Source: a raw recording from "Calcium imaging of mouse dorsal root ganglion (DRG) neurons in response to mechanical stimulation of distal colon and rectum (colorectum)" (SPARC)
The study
The authors image dorsal root ganglia (DRG) kept ex vivo and still connected to the mouse colorectum, to characterise how colorectal sensory neurons respond to mechanical and chemical stimuli and where in the ganglia they lie.

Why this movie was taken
It is one of many recordings made to survey responses ganglion by ganglion, and was not picked for what it shows. It films the T13 DRG of mouse 20200924 (saline group; sex and age not given). According to the file name the stimulus is graded colorectal distension (steps from 15 to 60 mmHg); onset times are not recorded. VGLUT2 sensory neurons express GCaMP6f, brighter when calcium rises; only a small share of a ganglion's neurons serve the colon. Left: widefield fluorescence, reduced in size. Right: the same field, aligned, showing each spot's rise over its baseline relative to its surroundings (black none, white 5%), lightly smoothed in space and time. The right panel hides field-wide changes; focus shifts, movement or debris can light it up, and rings or crescents during shifts are probably dust. The 175 frames are one in 7 of 1225, so brief events can be missed. No time stamps (complete recordings of the series last about 30 to 35 s); scale unknown.

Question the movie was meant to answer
Do any neurons in this ganglion change their calcium signal during colorectal distension, and if so which, when and for how long?

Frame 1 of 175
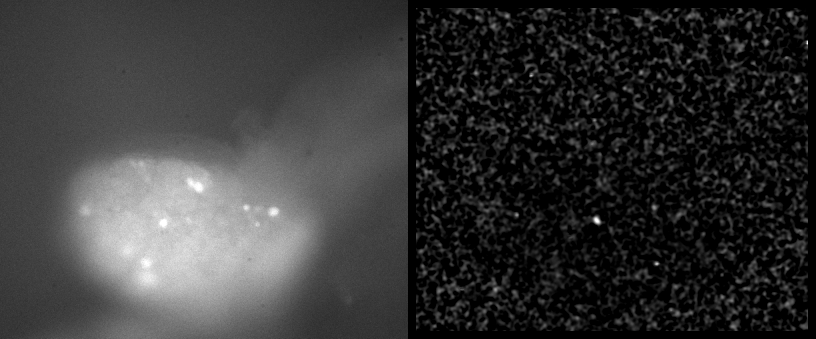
This ganglion houses the cell bodies of T13 sensory neurons, each with one axon that splits into a branch to the periphery and a branch to the spinal cord. The pale band leaving one end of the ganglion is probably its root or nerve. From other work, thoracolumbar colon afferents travel mainly in the splanchnic nerves; stretch of the gut wall depolarises their endings, and spikes that invade the soma open voltage-gated calcium channels. GCaMP6f reports that calcium entry, so distension should brighten only the few neurons that supply the colon and are sensitive to stretch.

Now the ganglion is largely quiet. A handful of somata glow steadily against a hazy background of out-of-focus neurons, but most, including the brightest, show no rise over baseline; their brightness probably reflects high expression, high resting calcium or poor health rather than firing. The exception is a small, dim cell near the middle of the ganglion, which already stands clearly above its baseline. It could be spontaneously active, recovering from earlier activity, or already responding, since stimulus onset is unknown; one frame cannot separate these. A weaker point nearer the root end lies close to a dark speck and may be debris.

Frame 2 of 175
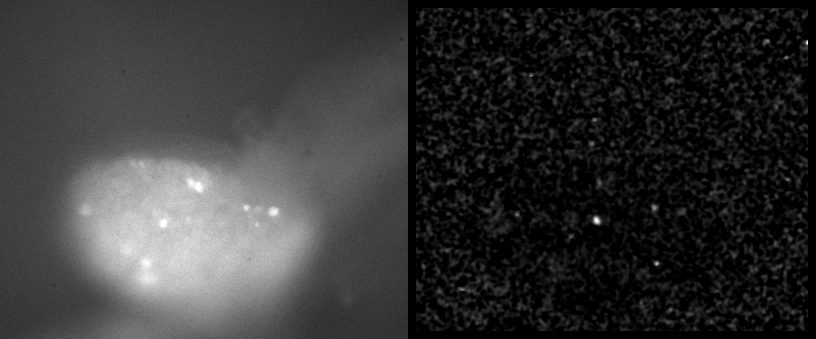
The ganglion stays largely quiet, and no neuron clearly begins a new response over this interval of roughly 0.2 s (if the recording is of typical length). The small mid-ganglion cell holds its calcium above baseline at about the same level, so its signal is not single-frame noise. In other neurons, GCaMP6f needs a few tenths of a second or more to fade after firing, so this interval is too short to tell continued spiking from slow calcium clearance after an earlier burst.

One soma in the small cluster near the root end stands slightly clearer above its surroundings, but it was faintly visible before and the change is close to the flicker, so it is only a candidate to follow. The point beside the dark speck persists unchanged, which still fits debris. New faint points lie outside the ganglion, where there are no somata, and are not neuronal responses.

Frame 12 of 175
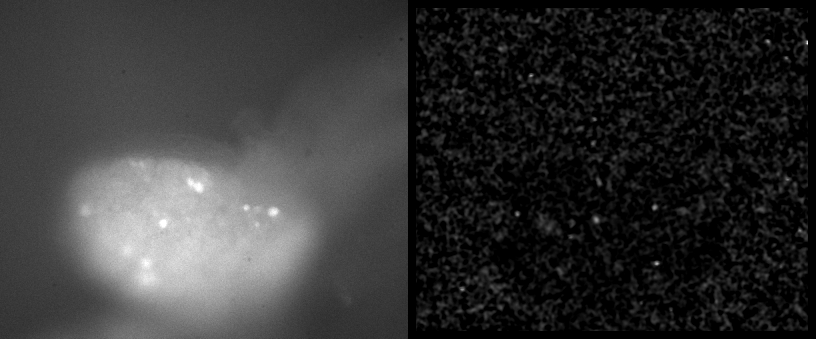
The small mid-ganglion neuron is now losing its calcium signal. Its rise falls to about half over roughly 2 s (if the recording is of typical length), yet remains the clearest in the ganglion. A fairly smooth decline with no rebound fits a cell whose firing has slowed, while membrane pumps, the endoplasmic reticulum and mitochondria probably clear the calcium that entered earlier. In DRG somata imaged the same way, GCaMP6f usually returns to baseline within 1 to 2 s of a spike (PMC6513768), so a fall this slow suggests either a large load or some remaining spikes. The spot does not move and no neighbour dims like it, so a focus shift is unlikely. This favours the tail of activity that began before the recording over a response still building, and gives no sign yet of a link to distension.

The candidate soma in the cluster near the root end flickers around the same faint level, so it has not developed a response. A faint, diffuse patch between the mid-ganglion cell and the far end appears late; it could be an out-of-focus neuron, but is still too close to background to call.

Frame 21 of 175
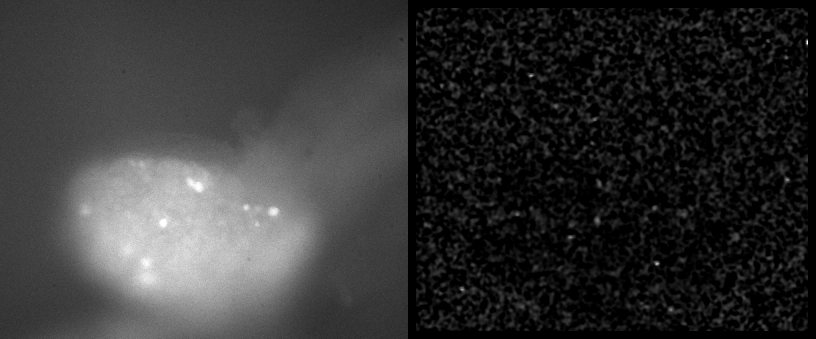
The small mid-ganglion neuron keeps losing calcium unevenly over roughly 1.5 to 2 s (if the recording is of typical length), while no other neuron starts a sustained rise. Its signal dips to about a quarter of the starting level, recovers part of the way, and ends near a third. The partial recovery is only a little above the flicker, but with so slow a decline it suggests a few late spikes on top of calcium that is still being cleared.

The diffuse patch toward the far end sinks back into the background, so it gives no support for a responding out-of-focus neuron. The candidate soma near the root end wavers and ends slightly fainter. Its bright neighbour shows a faint rise midway that is gone by the end, too weak to count as a response. The protocol published for this preparation holds pressure for 5 s steps (PMC6513768), and in a T13 recording from another mouse the tissue is displaced during the same part of the recording. A first, low step is therefore probably on here, but this ganglion does not move visibly and no afferent is recruited.

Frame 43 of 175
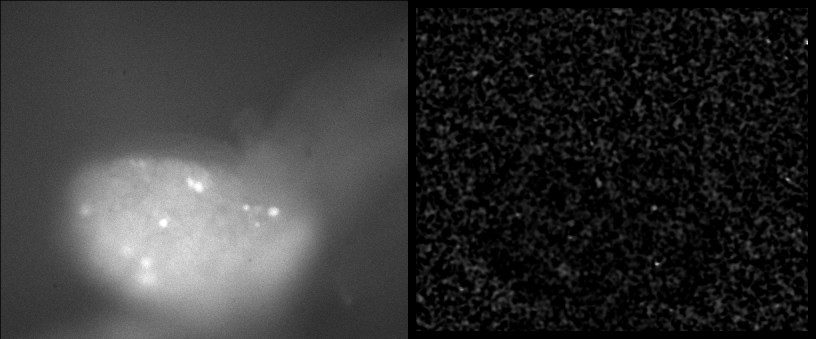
The small mid-ganglion neuron clears its remaining calcium slowly over most of this interval of about 4 s (if the recording is of typical length). It wavers at a faint level, roughly a tenth to a quarter of its starting signal, and reaches the background only shortly before the end. A tail this long suits occasional further spikes better than one burst followed by simple clearance.

As that cell goes quiet, a faint, soft patch swells beside the blurred pair of somata, on the side facing the root end, over about a second. It stands well above the flicker, so it could be a deep neuron firing a few spikes. The dust points begin to shift at almost the same moment, so the ganglion is being displaced slightly for the first time. In a second recording of this ganglion and in one from another mouse, the tissue also moves at or soon after this point, which suggests a pressure step tugging the nerve rather than chance drift.

The candidate soma near the root end and one of the bright paired somata along the ganglion's edge keep weak, wavering signals without a clear onset, so neither reads as evoked firing.

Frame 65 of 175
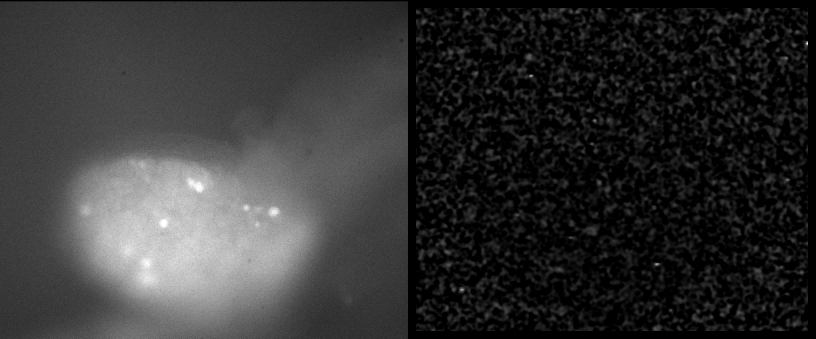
The ganglion remains slightly displaced for roughly 4 s more (if the recording is of typical length), and no soma starts a calcium rise that builds or lasts. The held displacement fits a sustained pressure step in the colon, though in this movie alone it could be drift. The soft patch beside the blurred pair falls back within about half a second and does not return clearly, so if it was an afferent responding to the start of a step, it fired only briefly. The small mid-ganglion neuron shows no renewed rise.

The candidate soma near the root end fades slowly toward the background, and the bright paired soma keeps its weak signal and then fades slightly; the lack of a clear onset in either argues against evoked firing.

A faint, diffuse patch beside the mid-ganglion cell wavers, and is clearest over the last few frames. It could be a deeper, out-of-focus neuron beginning to load calcium, but it is close enough to the flicker to remain only a candidate.

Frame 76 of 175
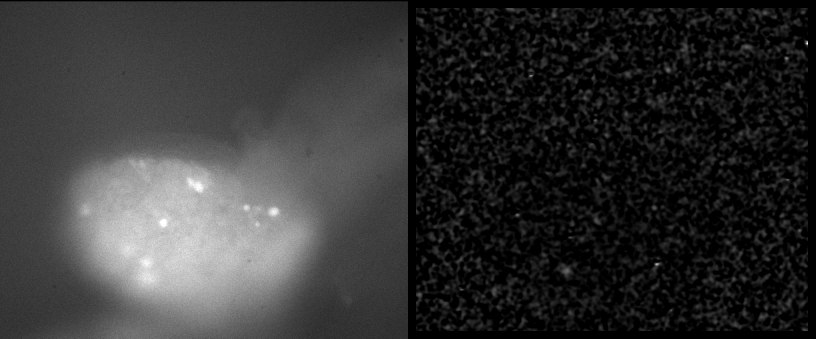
The small mid-ganglion neuron that was active at the start fires again, giving the sharpest onset so far. Its signal goes from background to a compact spot within about 0.4 s (if the recording is of typical length), at the same place as before, so it is almost certainly the same cell. It drops to less than half of that peak in about half a second, then holds there to the end of the interval. A fast rise and slower fall would fit a single spike or a short burst invading the soma; the held shoulder suggests a spike or two more, or slow clearance. The event begins slightly before the next small shift of the dust points, so it is not clearly driven by a new pressure step, and this cell was active before any movement, which favours spontaneous firing.

As the tissue shifts, the soft patch beside the blurred pair of somata, on the side facing the root end, rises again and is clear over the last few frames. It is where the brief swelling appeared at the first shift, so this is probably a deep neuron reacting a second time as tension on the nerve changes; a slight focus change is still possible.

The diffuse patch beside the mid-ganglion cell disappears quickly and gains no support.

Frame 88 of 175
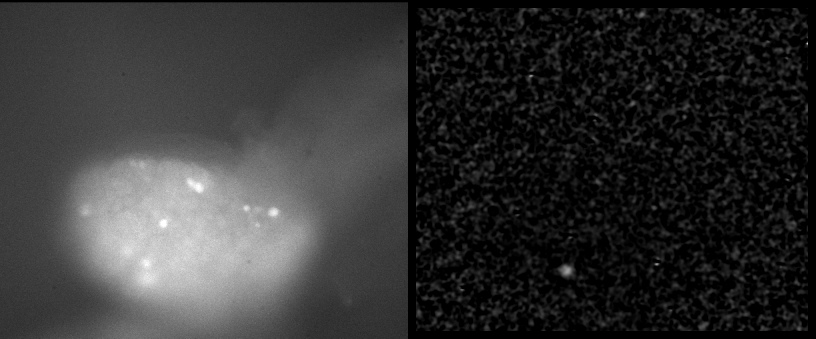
The neuron beside the blurred pair of somata has now loaded calcium, giving the strongest lasting rise to start in this recording. Its signal first sinks to a little over half, then climbs over about 1.2 s (if the recording is of typical length) to roughly twice its first peak, as a compact, soma-like spot that holds its level at the end. Calcium that builds in stages fits repeated spikes adding entry faster than the cell can clear it; in DRG somata imaged the same way, GCaMP6f transients start to sum once firing exceeds about 0.5 Hz (PMC6513768).

The neighbouring somata stay steady and the small displacement of the tissue is held, so a focus shift is now less likely. The cell is probably deep or dimly labelled, since no separate soma stands out there. The small mid-ganglion neuron meanwhile fades back toward background, so the two cells are not firing together.

This is the first good candidate for a distension-recruited colon afferent. In a second distension recording of the same ganglion, two other neurons also brighten during this held displacement, which supports a shared stimulus, although no pressure trace proves it.

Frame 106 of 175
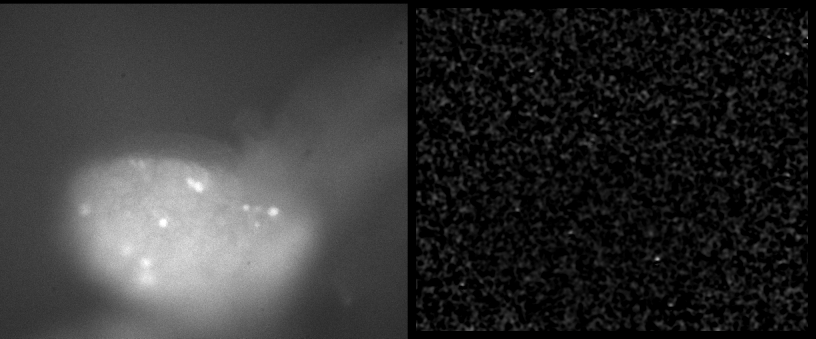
The neuron beside the blurred pair ends its calcium response in stages over roughly 3.5 s (if the recording is of typical length). Its signal dips slightly and returns almost to its peak, falls to about a third, recovers to nearly two thirds, and then drops to background in about a second. Peaks spaced by somewhat over a second fit a slow series of spikes or short bursts, each partly cleared before the next, rather than a steady train. In other recordings colorectal afferents near threshold give only a few spikes over seconds of stimulation (PMC6513768).

The main fall comes as the tissue relaxes part of the way back, and the last trace is lost just as the ganglion jumps further. The episode lasts about 6.5 s from its return at the second shift. Easing tension would explain the fall, but the final loss cannot be fully separated from movement: the bright soma at the ganglion's far edge begins to sharpen near the end, so the focal plane is tilting. The later recovery within the decline, with no matching change next door, still favours calcium.

No other neuron starts a rise that reads as firing, and the point beside the dark speck persists after this cell fades, as debris would.

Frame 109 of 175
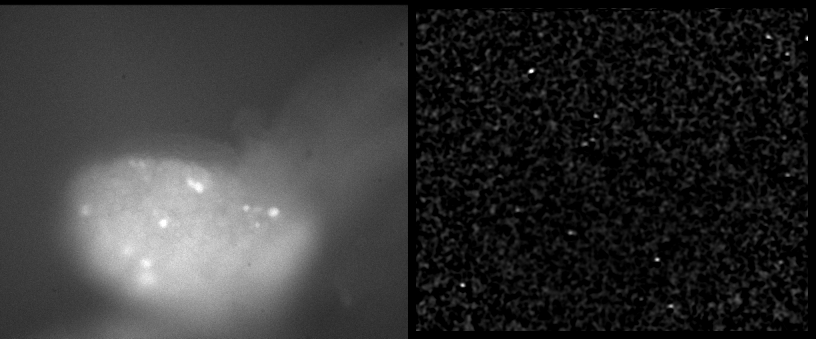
The ganglion jumps here, while its neurons stay at rest. Within about 0.6 s (if the recording is of typical length) the displacement of the tissue more than doubles, and sharp points strengthen together across the field, many of them outside the ganglion where there are no somata. Several sit just to one side of dark specks, all in the same direction, as fixed dust would appear when the tissue is realigned after moving. The points beside the dark speck and near the bright central soma brighten with them and hold, so both read as dust.

The soma at the far edge also brightens with the jump and holds its new level. A cell brought into sharper focus by the movement would do the same, so it is not counted as a calcium response. The neuron beside the blurred pair stays at background.

A second recording of this ganglion, and one from another mouse, jump at the same point, so this is very probably the start of a stronger pressure step pulling on the nerve rather than drift or handling. No afferent clearly responds to its onset.

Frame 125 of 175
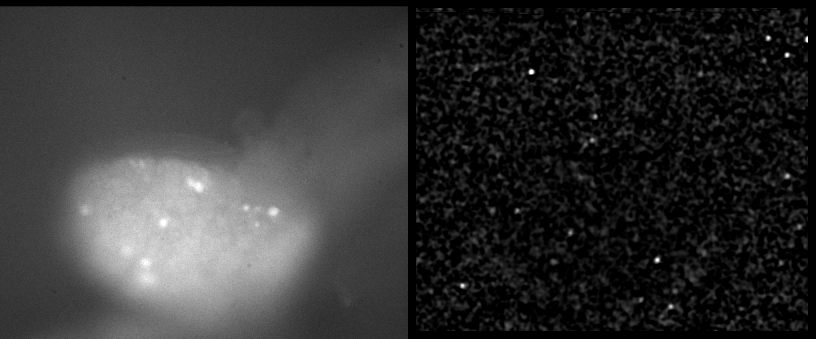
The ganglion is held displaced for roughly 3 s more (if the recording is of typical length) and is pulled about a third further, while no neuron starts a lasting rise. The sharp points stay lit together, inside and outside the ganglion, without the separate rises and decays expected of individual cells. A sudden pull followed by slow extra movement fits colon wall tension held by a pressure step, with the tissue creeping under load.

The neuron beside the blurred pair does not fire visibly again. If this is the stronger step, the cell has either stopped responding or been moved out of the focal plane, and these frames cannot tell which. A soft patch on the root side of the bright central soma, where a faint one wavered earlier, rises and falls within about a second. It is too wide for dust and clearly above the flicker, so a deep neuron firing once or a few times is possible, but the event is isolated.

The far-edge soma keeps a raised signal. Its outline has become narrower as its centre has brightened, with no gain in its total light, which is what better focus does; extra calcium would raise the total.

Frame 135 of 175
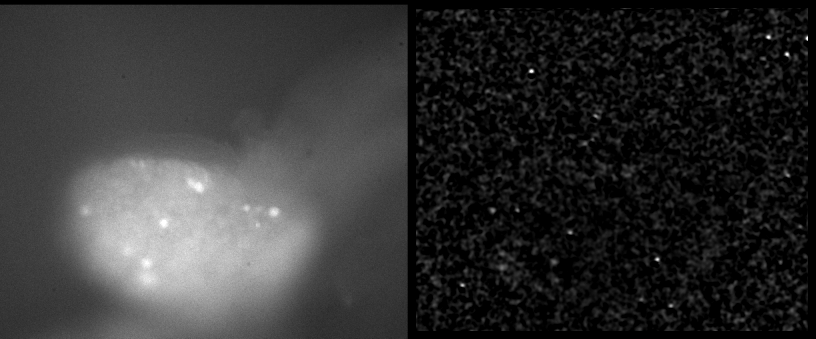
The ganglion springs part of the way back here, while its neurons show no clear response, over roughly 2 s (if the recording is of typical length). The fixed dust points, inside and outside the ganglion, shrink and weaken together about midway, and about a third of the displacement is lost within a second. The displaced period lasted about 5 s, the published length of one pressure step in this preparation (PMC6513768), and two companion recordings relax at the same moment. The strongest step has therefore probably just been released.

The soma at the far edge of the ganglion keeps a steady, slightly rising signal, and the sharper soma of the blurred pair stays weakly raised. Both have become narrower as well as brighter in the centre, so better focus explains them more simply than calcium entry. A diffuse patch between that pair and the ganglion's far edge appears, fades and returns; it could be a deep neuron, but it does not build. The release itself has not yet evoked an afferent response that stands out.

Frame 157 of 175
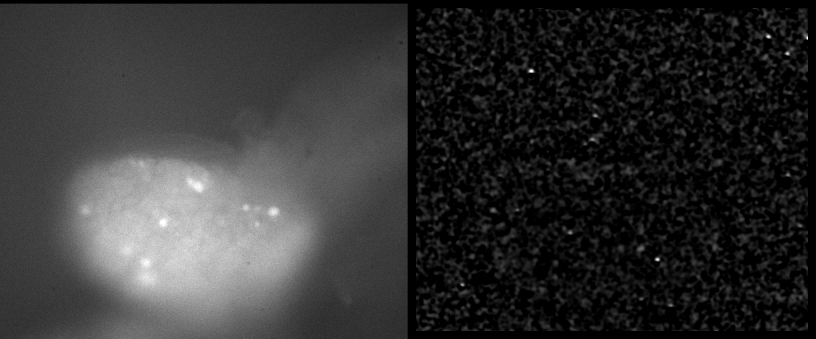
A neuron between the bright central soma and the root-end cluster, nearer the cluster, now loads calcium. It emerges from the background soon after the tissue springs back, climbs over about 2 s (if the recording is of typical length), holds a plateau for 1.5 to 2 s and has dropped to about half by the end. Its peak is about two thirds of the earlier response beside the blurred pair and far above the flicker. A slow climb to a plateau fits repeated spiking rather than one brief burst. It lies well away from the mid-ganglion cell that fired earlier, so it is a separate neuron. The dust points change little while it rises and falls, so movement is an unlikely cause. If the pressure has just been released, this could be an off-response or after-discharge, but spontaneous firing is equally possible.

A second, softer patch nearby, toward the dark speck, begins to rise a little later and is still growing at the end. It is too early to call it firing.

The far-edge soma holds its raised level with a small dip near the end, and the blurred pair's sharper soma and the diffuse patch beside it sink toward background, which favours focus or noise over sustained firing.

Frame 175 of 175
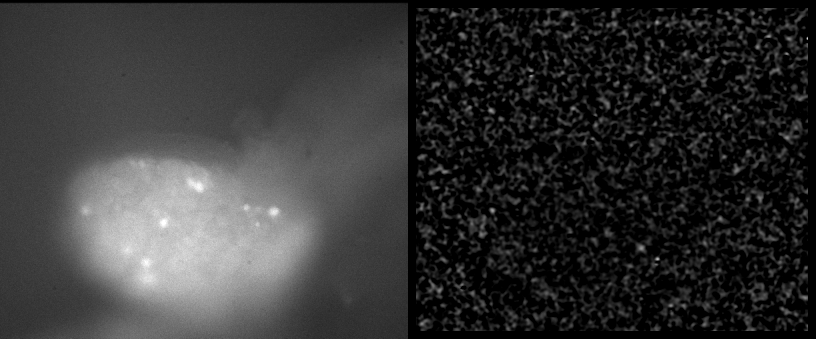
Two neighbouring neurons on the root side of the ganglion change in opposite directions over the final 3 to 4 s (if the recording is of typical length). The cell nearer the root-end cluster completes its response, fading to background over about 2 s, as expected when firing stops and calcium is cleared. The dimmer cell toward the dark speck keeps gaining calcium: its soft, soma-like spot climbs, with a brief dip, to about the level its neighbour reached at its plateau. It is broader than the dust points and grows while they fade together, which favours spiking in a deep cell over displacement. The recording ends before any recovery, and the stronger flicker of the last frame, probably a smoothing limit, leaves its final level uncertain.

The fading dust suggests that the tissue is still creeping back toward its earlier position. No wider group of neurons joins in. Overall, the ganglion shows a few separate responses rather than a population one, which fits its sparse colon supply. These two late rises follow the probable release of pressure, so they are not simple responses to a held stretch.

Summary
VGLUT2 sensory neurons in the T13 ganglion report firing through GCaMP6f: spikes reaching the soma open calcium channels, and slower clearance dims the cell. From other work, colon stretch recruits only a small share of these neurons. Most stayed at rest here (times assume a 30 to 35 s recording). A small mid-ganglion neuron began with raised calcium, fell to half in about 2 s and was quiet by 8 s; the same cell fired again near 14 s. A neuron beside the blurred pair swelled briefly near 8 s, then loaded calcium in stages from about 14 s, peaked near 17 s and was lost by about 20 s. Late on, a neuron near the root-end cluster held raised calcium from about 26 to 31 s, and a dimmer cell toward the dark speck was still rising at the end. Meanwhile the tissue moved in steps: a small shift near 8 s, a second near 14 s, a large jump near 20 s and a partial return near 25 s.

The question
Yes, a few neurons changed their calcium, and for one of them a link to distension is probable. No pressure trace exists, but the tissue's movement probably marks the steps. In a T13 distension recording from another mouse, displacement comes in four separate blocks (about frames 8 to 32, 40 to 64, 73 to 97 and 106 to 130). Each lasts about 5 s, the published step length (PMC6513768). This ganglion moves at the last three onsets, as it does in a second recording. On that reading, the neuron beside the blurred pair responded briefly at the second step (frames 38 to 44), strongly during the third (from frame 72), and was gone by frame 106, as the fourth began. The mid-ganglion cell was raised at frame 1, before any step, still at about a third of that level at frame 21 and quiet by frame 40; its second event (frames 69 to 71, with a tail to about 85) began just before the third step, so it is probably spontaneous. The cell near the root-end cluster (about frames 136 to 163) and the dimmer one (from about 141 to the end) rose after the probable release. The points shared across the field at frame 125 are dust. Sampling one frame in seven and the field-wide subtraction could hide brief, weak or widespread responses.

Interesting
1. The clearest responder fired at the probable second and third steps but not visibly at the strongest. It could be an afferent that adapts, or the large displacement may have carried it out of focus. In a second recording of this ganglion, two other neurons also brightened during the third step. Confidence in a stimulus link is moderate; in the cause of the silence, low. A recorded pressure trace, randomised step order, imaging in several planes at once and a nerve block between colon and ganglion would separate these.

2. Two neighbouring neurons loaded calcium only after the tissue sprang back. They may signal release, mucosal flow as the colon empties, or nothing related to the colon. Confidence that they rose is fairly high for the first and moderate for the second; that release caused it is low. Repeated steps with fast and slow release would test it.

3. Some bright somata changed with movement rather than activity: the far-edge soma became brighter in the centre but narrower, with no gain in total light, while one near the root end blurred. I am fairly confident this is tilt of the focal plane. Why the brightest cells show no clear transient is unknown (high expression, high resting calcium or damage), and the brightest sits at the ceiling of the displayed range. A calcium-insensitive reference dye, brief high potassium and a viability stain would help.

